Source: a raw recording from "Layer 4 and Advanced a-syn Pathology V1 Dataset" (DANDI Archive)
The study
Alpha-synuclein preformed fibrils, which seed Lewy-like aggregates, were injected into mouse primary visual cortex (V1). Neuronal calcium was then imaged there in vivo, in layer 4 at 3-6 months and in a second mouse line at an advanced stage of pathology.

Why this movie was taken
It is one of many runs in the collection, not chosen for what it shows. It is a spontaneous activity run in live Scnn1a-Cre:GCaMP8s mouse 1152, 5 months after injection; the file does not say whether fibrils or a control were injected. Two-photon imaging shows GCaMP8s, mainly in layer 4 excitatory neurons; it brightens when they fire and does not label aggregates. Left: fluorescence. Right: dF/F in the same field against each pixel's 30th percentile in this clip, black 0% to white +90%; fine speckle is noise, embossed edges are motion. The clip covers 59.6 s in 150 frames, each averaging 4 raw frames taken at 10 Hz (raw frames 935-1534 of 3000), so brief events are blurred. Frames were rigidly aligned and smoothed; bleaching was not corrected. Scale is not recorded; the view may be rotated or mirrored.

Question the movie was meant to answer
Which cells, if any, change in calcium signal during a spontaneous run, when, and how are they distributed across the field?

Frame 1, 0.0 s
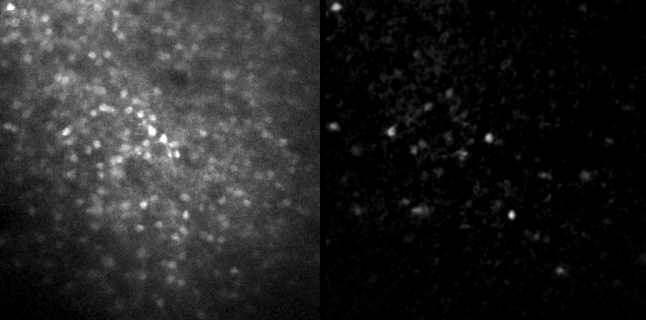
These are mostly layer 4 excitatory neurons in the visual cortex of a living mouse, and at this moment only a small, scattered minority is clearly active. Layer 4 neurons receive thalamic visual input and excite one another and the upper layers. With no stimulus programme, their firing reflects ongoing thalamic and recurrent drive, shaped by local inhibition and arousal. Spikes open voltage-gated calcium channels, and GCaMP8s brightens as it binds the calcium that enters; the signal then outlasts the spikes while calcium is cleared.

Many small, round somata stand out against a diffuse glow, probably from neurites and out-of-focus cells. In dF/F, a handful of compact, soma-sized signals stand well above baseline: one cell in the central row of bright neurons, one below it, and others toward the edges, with quiet cells between them. A similarly bright neighbour in that row shows little dF/F, so its brightness probably reflects high indicator expression or sustained calcium rather than a transient.

The run asks which cells fire, and whether together. In other work, synuclein aggregates have been linked to altered cortical activity, but this mouse's treatment is unstated and aggregates are unlabelled, so this pattern cannot be attributed to pathology.

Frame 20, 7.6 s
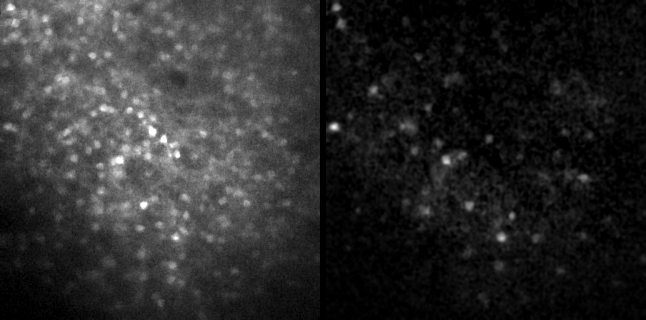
The active set of neurons turned over during these seconds, with cells firing in separate bouts, although two of them started almost together. The active central-row neuron faded to a low by 1.6 s, surged at 2.4 s and stayed high through 5.2 s. The neuron below it fell almost to baseline by 2.0-2.4 s, then jumped at 2.8 s and stayed bright to about 6.8 s. Both are now weak, while a cell left of the row, climbing since 6.8 s, and another lower in the field have lit up. A left-edge neuron was active for much of the interval.

GCaMP8s usually decays within about a second of a brief burst, so plateaus of 3-4 s probably mean repeated spiking that renews the calcium load. The two onsets fall within one frame of each other, which fits a shared trigger; their different durations suggest that each cell's own input or excitability set how long it fired.

The tissue between somata was darkest at 4.0 s, brightened by roughly a tenth at 4.8 s and fell again by 5.6 s. It now shows a milder, patchy rise, strongest around the newly active cell. This could be calcium in dendrites and axons as shared drive increases; the tissue slipped slightly sideways at 4.8 s but is nearly still now.

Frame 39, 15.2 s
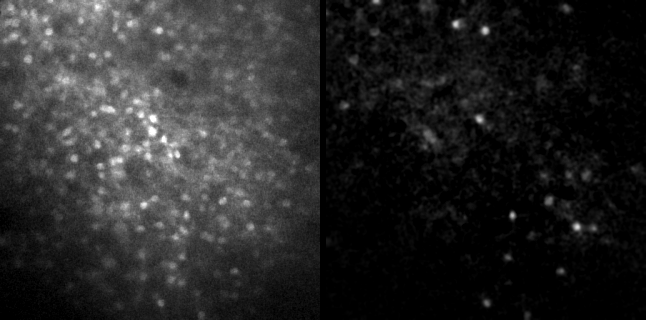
The network passed through two brief field-wide rises, a lull and then recruitment of a different set of neurons. At 8.8 s the cell left of the central row was at its peak as the neuropil brightened across the field. Dark pits beside somata and a brief sideways slip mean that rise cannot be read as purely neural. A larger rise followed at 10.4-10.8 s with almost no sideways movement, so common input, such as an arousal change, is a better explanation there. In layer 2/3 of this area, neuropil signals are coherent over at least 200 micrometres [PMC5519560].

The left cell then faded as its immediate neighbour stayed lit to 11.2 s, and the left-edge neuron, bright through 10.0 s, was quiet by 13.6 s. By 14.0 s few somata stood above baseline, probably because drive fell and calcium was cleared.

A neuron at the upper end of the central row fired at 10.8-11.2 s, decayed, and has now fired again. The neuron below the row, active at the start of the clip, began another bout near 11 s and stayed raised straight through the lull, probably by repeated spiking. A one-frame rise at 14.8 s came with another sideways slip, yet several cells recruited then remain lit, mainly near the upper edge and in the lower right. Ensemble membership therefore keeps shifting.

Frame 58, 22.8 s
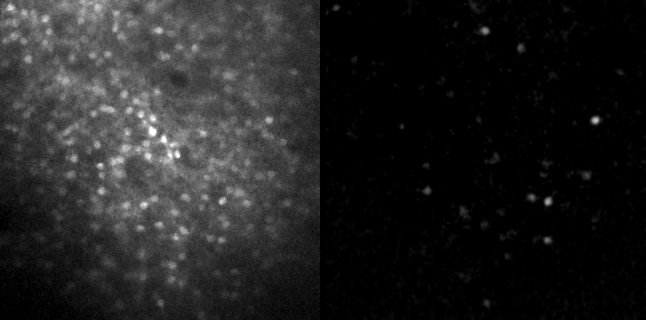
The network went through its deepest lull so far and then a regional bout that several neurons joined in sequence. By 17.6 s the tissue between somata had gone dark, reaching a low at 18.0 s. The earlier lower-right cells were fading, as was the neuron at the upper end of the central row, which had almost returned to baseline by 20.0 s.

Two close neighbours in the lower right then fired in overlapping bouts. One peaked at 18.8-19.2 s and slid slowly, while the other, active briefly around 15 s, climbed from 19.2 s to a plateau at 20.8-22.0 s. This staggering could reflect local excitation or separate inputs; the timing cannot tell which. A right-hand neuron climbed over the same seconds to a plateau from 20.8 s. An upper-edge neuron that had lit up near 15 s surged again, peaking at 21.2 s, and the cell below the pair peaked at 21.6 s.

Neuropil rose across the whole field at 21.2 s, withdrew to the lower half by 22.0 s and collapsed at 22.4 s. The tissue hardly moved sideways at the collapse, which favours waning shared drive, although a focus shift remains possible. The cells that peaked remain partly raised, probably because calcium is still clearing or a few spikes continue.

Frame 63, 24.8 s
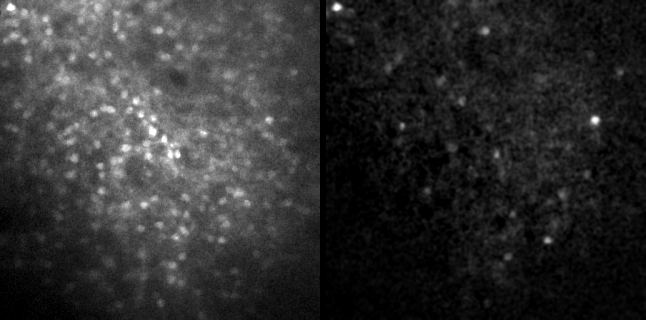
The network left its lull and entered another spell of broadly shared drive, with a few neurons firing strongly on top of it. A neuron in the upper-left corner, barely raised at 22.8 s, lit up from 23.6 s, was intense by 24.0 s and has stayed so. It brightens in raw fluorescence too, and the second-long plateau probably means repeated spiking.

The two lower-right neighbours decayed into the background by about 24.4 s, as expected once firing stops and calcium is cleared. The cell below them dimmed, then recovered from 24.0 s, and the right-hand neuron sagged before surging at 24.8 s. Those rebounds show renewed firing rather than slow clearance alone.

Neuropil signal began rising at 23.6 s and is now highest through the centre and upper right, while several central somata rise only weakly. Common thalamic or arousal-related input could raise neurite calcium while bringing few cells to strong firing, though a small focus shift remains possible.

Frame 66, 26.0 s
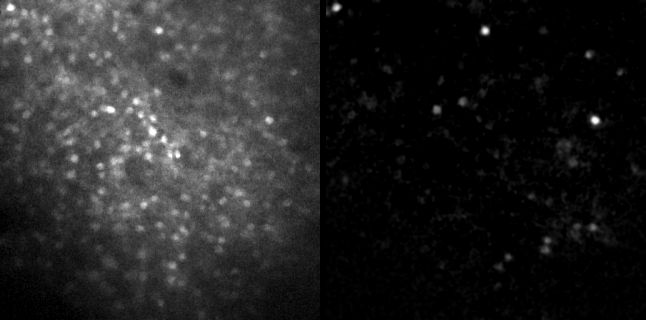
Background drive fell away between 25.6 and 26.0 s, while a few neurons kept high calcium. The neuropil signal stayed raised through 25.6 s, then dropped by about a tenth of baseline across the whole field within one frame, leaving a weak patchy remnant in the right half. GCaMP8s can decay this quickly if shared input stops abruptly. The tissue barely moved sideways across the drop, so loss of common input is the simplest reading, but a change in focal depth cannot be excluded.

The somata did not follow the neuropil. The right-hand neuron stayed intense throughout, and the upper-edge neuron surged by 25.2 s and held, so both were probably still spiking. The upper-left corner neuron has dimmed slightly. Two more cells, one left of the central row and one near the upper right, joined at 25.6 s and are already weaker, consistent with shorter bursts. In the lower right, a neighbour just below the previously active cell also rose. Recruitment therefore remained sparse and cell-specific, even late in the shared rise.

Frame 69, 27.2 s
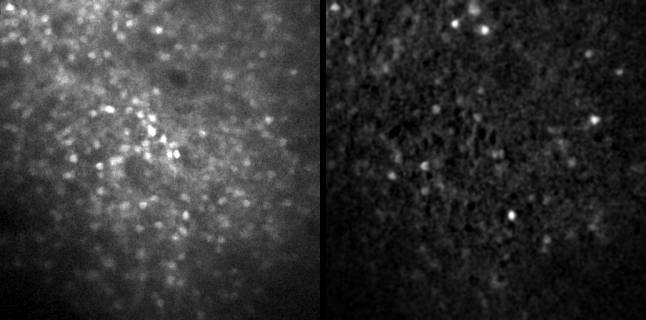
Shared drive probably returned after a lull of less than a second, bringing in a partly new set of neurons. The neuropil stayed quiet through 26.4 s, apart from a faint rise toward the upper left, then brightened across the field at 26.8 s and further by 27.2 s. Paired dark pits and displaced edges around the central somata show that the tissue also slipped sideways, so some of this rise, and the weak doublet at the end of the central row, may not be calcium.

The clearest recruit is a lower-central neuron, silent at 26.8 s and intense at 27.2 s in raw fluorescence too. It is the same cell that fired below the central row in the first 16 s, so this is a new bout from a recurrently active neuron. GCaMP8s rises fast enough for a burst to do this within one frame. The upper-edge neuron dimmed and then rebounded as its left neighbour lit up, suggesting renewed firing. Two left-central cells climbed more gradually, although motion may exaggerate them. Meanwhile, the upper-left corner neuron faded and the right-hand neuron began to dim, as expected if their spiking slowed.

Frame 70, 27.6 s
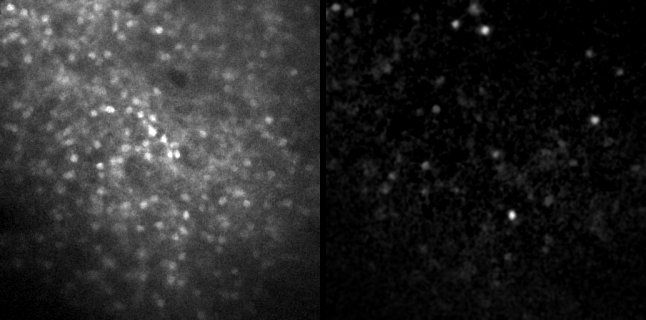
The second shared rise ended almost as abruptly as the first, and calcium stayed high in only a few neurons. Neuropil signal fell across most of the field within one frame, leaving faint patches below and to the right of the central row. The dark pits around the central somata vanished at the same time, so tissue settling back into place probably explains part of the drop, alongside any loss of common input.

With the tissue steadier, one member of the doublet at the end of the central row remains as a compact, round soma while its partner is gone. The survivor therefore probably carries real calcium, and the partner was probably largely motion. The two left-central cells also persist, though dimmer, which supports modest activity there.

The lower-central recruit and the upper-edge neuron remain intense, from continued spiking or calcium not yet cleared. The upper-edge neuron's left neighbour has lost nearly half its signal but is still clearly raised, so its firing slowed rather than ended.

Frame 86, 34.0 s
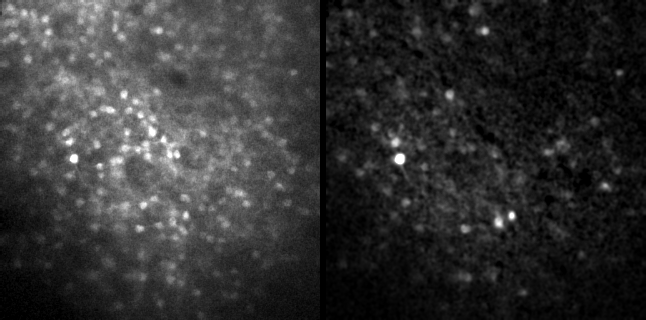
The network fell into a deep lull, recovered slowly and then stepped up abruptly, ending with one neuron left of the central row firing very strongly. Neuropil was darkest at 28.8 s while a few upper-left somata stayed active, including one that peaked at 29.2 s. It crept up to 32.0 s, dipped at 32.4 s and jumped by about a tenth within one frame at 32.8 s, staying high to 34.0 s. The tissue slid sideways at that jump, leaving dark pits along the central row, so movement probably adds to the step.

The left-central neuron was modestly raised at 30.8 s, sank, then climbed from 32.8 s to the display ceiling by 33.2-33.6 s, in raw fluorescence too. From 33.6 s a thin process runs from its soma, probably a dendrite whose calcium rises as spikes propagate back into it. The cell just above lit up at 34.0 s, from local excitation or shared input.

The lower-central recruit dipped at 28.8 s but has otherwise stayed intense for nearly 7 s, which favours renewed spiking over slow clearance; its left neighbour joined from 33.6 s. A neuron at the top of the central cluster also rose then. The right-hand neuron faded to near baseline by 30.8 s.

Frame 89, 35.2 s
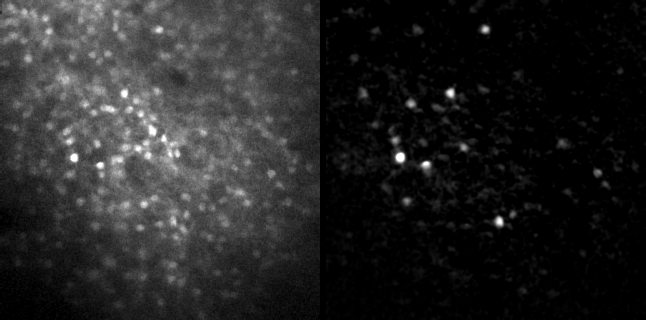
Shared drive fell away again while several strongly firing neurons held their calcium, and firing passed between some close neighbours. Neuropil signal persisted through 34.8 s, then collapsed by about a tenth of baseline at 35.2 s. The tissue had jumped between 34.4 and 34.8 s and was still displaced at the collapse, so settling does not explain the fall; loss of common input is more likely, though a focus change is possible.

The left-central neuron stayed saturated throughout, which favours continued spiking, yet its thin process faded after 34.0 s; falling dendritic calcium or a small focus shift could explain that. The cell above it peaked at 34.4 s and is decaying, while a neuron to its lower right lit up at 34.8 s, in raw fluorescence too, and has held. A neuron in the upper left lit up at 34.8 s as well.

The lower-central recruit has finally faded after its long bout, and its left neighbour is now the stronger. That neighbour and the neuron at the top of the central cluster both dipped at 34.4 s before surging; because the dips fell among tissue jumps, they may not be pauses in firing. The upper-edge neuron instead peaked at 34.4 s, so the dip was not field-wide.

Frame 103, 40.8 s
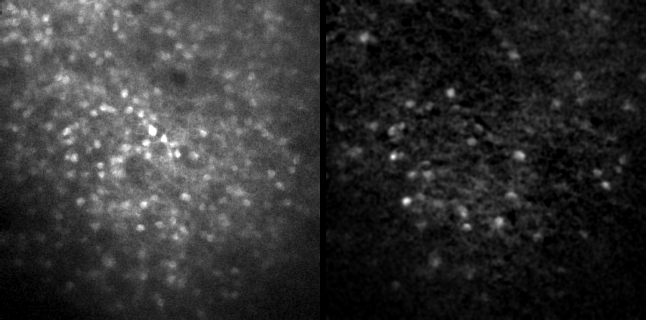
The network had a brief, regional rise in activity, then a lull broken by two short neuropil rises, and shared drive is now probably returning. At 36.0 s neuropil brightened mainly toward the upper left, where a left-edge neuron lit up; both had fallen sharply by 37.2 s, fitting a short burst under local drive. At 36.4 s, as the tissue jumped, a neuron below the left-central cell and one in the lower centre lit up together. Both outlasted the jump, so their calcium is probably real.

The lull was deepest at 37.6 s but not silent. The neuron at the top of the central cluster stayed raised throughout, and the one below the left-central cell is still bright, probably through repeated firing. The left-central neuron and its lower-right neighbour decayed over 2-3 s, and the upper-edge neuron faded by 38.8 s, as expected when spiking winds down and calcium is cleared. A separate, smaller signal immediately left of the left-central soma had appeared by 38.8 s and outlasted it; the timing does not show that one drove the other.

Neuropil rose everywhere for one frame at 38.4 s and in the upper right at 39.2-39.6 s. A neuron right of the central row climbed from about 39.6 s and has strengthened as neuropil rises broadly. The tissue shifted slightly at 40.4 s and dark pits remain, so that rise is only partly trustworthy.

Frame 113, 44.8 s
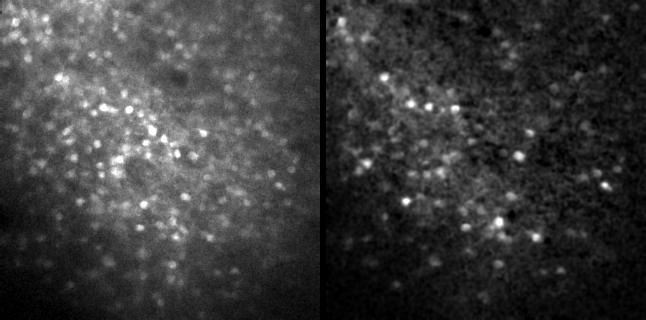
The network entered its most widely recruited state so far, and firing became concentrated in the upper-left part of the field. At 42.0-42.4 s neuropil rose across the field, most at lower left. Three neighbours just above the central row then built up. The middle and right ones climbed together from about 42 s, while the left one, still moderately raised from a bout that began near 35 s, surged at 43.6 s. All three are now intense, in raw fluorescence too. At 44.8 s a neuron further up-left, one toward the left edge, a lower-central neuron and several others stepped up within a single frame. Most strongly active somata now lie in the upper left. That near-synchronous step favours common input, while the earlier staggered onsets allow local excitation too.

Neuropil rose and sank twice, then climbed again, most in the left half but also on the right. From 40.4 s the tissue sat slightly displaced, which explains persistent dark pits and could add to the background rise. The last step came without further sideways movement.

Elsewhere, the neuron right of the central row peaked around 42.0-42.8 s and partly decayed. The cell below the left-central neuron stayed bright throughout, so its bout now exceeds 8 s, probably through repeated spiking.

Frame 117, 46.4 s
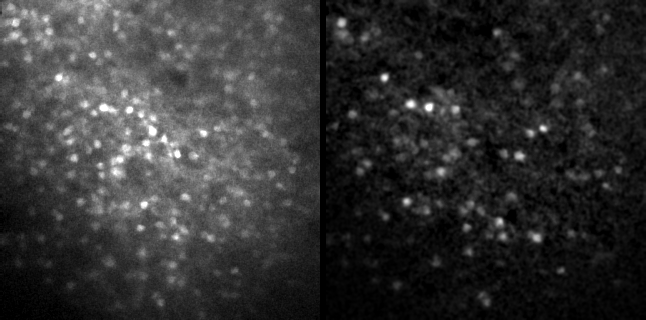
The upper-left bout is winding down cell by cell as the shared drive eases. Neuropil signal was highest and broadest at 45.2 s and then declined unevenly, losing its upper-left emphasis, although it is still raised across the whole field. This slower fall fits declining input plus calcium clearance better than the earlier one-frame collapses did, though some motion edges persist.

The somata are separating by how long they keep firing. The trio's right neuron faded from 46.0 s, while its left and middle neighbours and the cell further up-left stayed intense, probably still spiking. The cell toward the left edge, the right-hand neuron and the lower-central neuron all declined, and the long-active cell below the left-central neuron has begun to dim.

Turnover continued elsewhere. Near the upper-left corner a neuron just below the one that fired at 24 s, raised since about 43 s, peaked at 46.0 s and is now falling. Right of the central row a neuron rose from 45.6 s beside an already active one and is now the brighter of the two. Some firing therefore began as common drive waned, suggesting cell-specific input.

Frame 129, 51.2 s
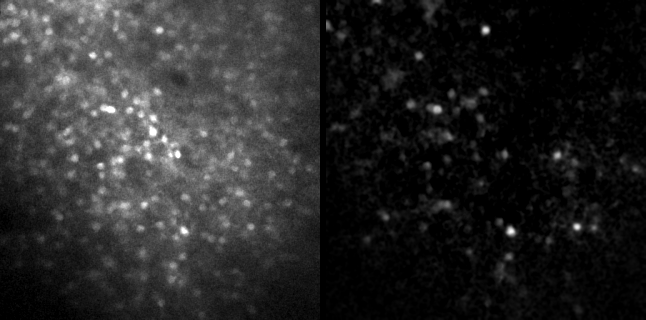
The network rose modestly once more and is now sinking into a lull, with firing confined to fewer neurons. Neuropil signal brightened around 48.8-49.6 s, left the upper right by 50.4 s and most of the field by 51.2 s, though it has not dropped as low as in earlier lulls. This staged retreat fits waning common drive, although a slow focus shift could contribute.

The upper-left bout has nearly ended. The cell further up-left faded by 48.0 s, and the trio's left and middle neurons held until about 49 s before declining. From 48.8 s a soma immediately right of the middle one joined it and has outlasted it. The left neuron kept its position, so this is probably a neighbour firing rather than displacement.

A similar handover occurred lower down: one cell faded while its lower-right neighbour surged between 49.6 and 50.4 s. Another neuron in the lower left of the centre rose from 48.0 s, peaked near 50 s and is already falling. A lower-right neuron has stayed intense since 48.0 s, probably by repeated spiking, and one near the upper edge has just strengthened, in raw fluorescence too, so cell-specific firing persists without much shared activity.

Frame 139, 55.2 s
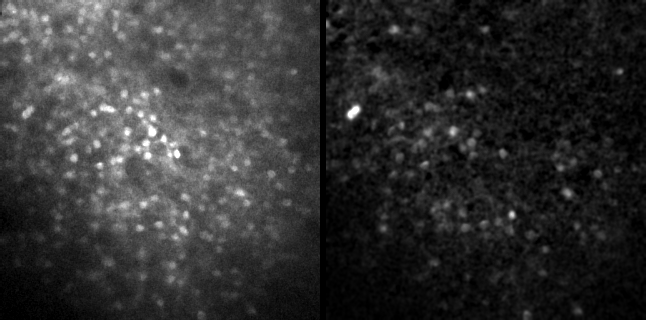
The network replaced nearly its whole active set across a lull, and weak shared drive may now be returning. The lower-central, lower-right and upper-edge neurons dimmed over about 2 s, as expected when spiking stops and calcium is cleared. Neuropil made a short rise at 52.0-52.8 s, when the cell just above the lower-central neuron fired. This is the recurrent lower-central cell of the clip's first half. By 53.2 s almost no soma stood out strongly.

At 53.6-54.0 s three new sites switched on while the surrounding neuropil stayed low: a left-edge site, a neuron at the upper right of the central cluster and one in the right half. This favours cell-specific input over a field-wide event. The left-edge site, faint at 53.2 s, has stayed near the display ceiling since, in raw fluorescence too, probably through repeated spiking. Its elongated, two-lobed shape suggests two touching somata or one soma with its proximal dendrite. The other two have lost part of their signal.

At 55.2 s neuropil and several central somata rose weakly together, although dark pits in the upper-left corner and a small sideways slip show movement. The recurrent lower-central cell, nearly quiet by 54.4 s, has fired again.

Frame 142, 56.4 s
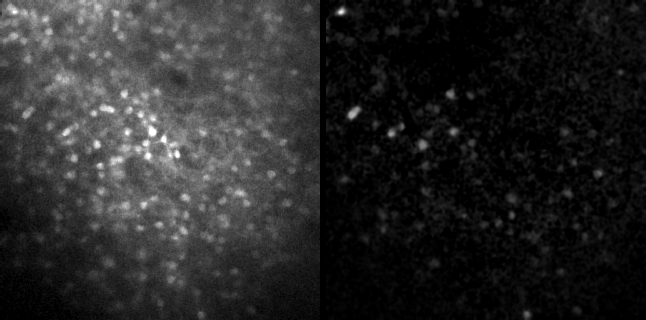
The weak shared rise did not develop into a wider bout: background drive faded over about a second, while a few neurons began or kept firing. Neuropil signal left the upper right first, lingered at lower left and lower right at 56.0 s, and is now low nearly everywhere. This staged retreat fits waning common input, although a slow focus shift could contribute.

In the upper-left corner a neuron lit up by 55.6 s and has stayed bright after the nearby dark pits cleared, so it probably carries real calcium. It sits immediately beside the corner neuron that fired at 24 s, which is silent now, so this is a different cell. Left of the central cluster, the lower member of a close pair strengthened by 56.0 s, in raw fluorescence too, and a soma to its lower right climbed through 56.4 s. These cells were recruited as drive fell, again suggesting cell-specific input.

The left-edge site is dimming over about a second, its two lobes fading together, as expected if spiking slows and calcium is cleared. The cell above the lower-central neuron has also decayed.

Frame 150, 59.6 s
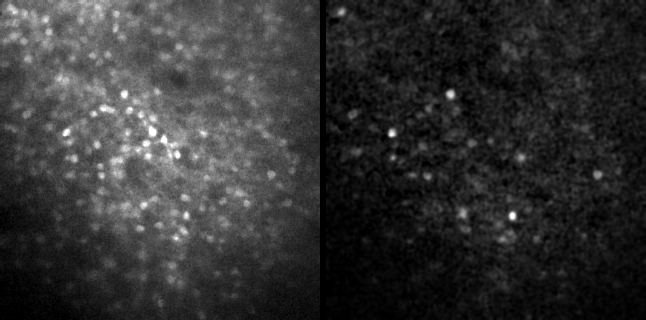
The network ended the clip with three neurons in sustained bouts, as shared drive probably began another rise. The neuron at the top of the central cluster, which had a long bout from about 34 s, strengthened from 56.8 s and stayed intense. The recurrent lower-central neuron, only faint at 56.8 s, was strongly lit by 57.6 s and has held for about 2 s. Left of the cluster, the close pair diverged: the upper member was raised to 58.0 s and then faded, while the lower was intense from 58.4 s. All three also brighten in raw fluorescence, and such plateaus favour repeated spiking.

These bouts persisted through 58.4-58.8 s, when neuropil was almost dark, so strong firing again did not need field-wide drive. The left-edge site dimmed as calcium cleared, while the upper-left corner cell sagged but stayed partly raised.

Neuropil then rose broadly from 59.2 s, alongside weaker signals right of the central row and at lower centre. The tissue moved only slightly at that moment, so common input is a reasonable explanation, though dark pits in the row mean motion may contribute. Over the minute, sparse, shifting neuronal activity dominated, with intermittent shared rises only partly separable from motion.

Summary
Layer 4 excitatory neurons combine thalamic input with recurrent excitation, limited by local inhibition. Spiking admits calcium, which GCaMP8s reports. Through the minute a small, changing minority of neurons fired against a fluctuating neuropil signal. Early bouts (0-15 s) turned over within seconds. Near 19-22 s several right-sided neurons rose in sequence. Shared rises at about 24-25.6 s and 26.8-27.2 s each ended within one frame; tissue movement accompanied the second but hardly the first. A lower-central neuron, active in several bouts from the first frame to the last, stayed intense for nearly 7 s from 27.2 s. A left-central neuron saturated at about 33.2-36 s with a process briefly visible. The network was most active from about 41 to 50 s. Neuropil stayed raised, up to about 20 somata were clearly active at once instead of roughly 2-14, and upper-left neighbours built up, stepped up together at 44.8 s and dropped out at different times. Activity was sparse by 53.2 s; three neurons held sustained bouts at the end. Plateaus probably reflect repeated spiking, and fading fits calcium clearance once firing slows.

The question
The movie answers this partly. It clearly shows that scattered individual somata change calcium, in bouts lasting under a second to more than ten seconds. Good examples, also bright in raw fluorescence, are the upper-left corner and right-hand neurons at 24.8 s, the left-central neuron at 34.0 s, the upper-left group at 44.8-46.4 s and the three neurons at 59.6 s. Active cells are spread among quiet ones, with regional clustering, most clearly in the upper left around 44.8-46.4 s. Neuropil rises of roughly a tenth of baseline recur across the whole field. Some coincide with sideways slips (8.8, 14.8, 27.2, 32.8 s) but others do not (10.4, 21.2, 38.4, 44.8 s), and other spontaneous runs, including two other mice, fluctuate by a similar amount. Part is therefore probably shared drive, but focus changes and light fluctuations are not excluded. Short bursts are blurred and the 30th-percentile baseline can hide steady activity. Treatment is unstated and aggregates are unlabelled, so no conclusion about synuclein follows.

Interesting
1. Some neurons recur. The same lower-central soma fired in about seven bouts across the minute. The neuron at the top of the central cluster and one left of it tended to be active together (correlation about 0.6), but the lower-central cell followed neither. Recurrence: confident. Assembly: low, because few bouts make up the correlation. Test pairwise correlations against time-shuffled traces across all 3000 raw frames.

2. Strong somatic bouts persisted while neuropil was nearly dark, as at 58.4-58.8 s. Firing may depend on cell-specific input or excitability. Moderate confidence. Motion-corrected, neuropil-subtracted traces with pupil and running records would test this.

3. Several neurons stayed bright for 7 s or more; one below the left-central cell kept at least half of its baseline above rest for over 11 s. This could mean sustained spiking, or slow calcium clearance from high indicator expression or cell stress. Moderate confidence in spiking, since some dipped and rebounded. Cell-attached recording with simultaneous imaging would decide. In other work, fibril-seeded mice showed raised spontaneous activity and synchrony in layer 2/3 of somatosensory cortex [PMC8643497], so comparing known fibril and control mice would test a pathological link.

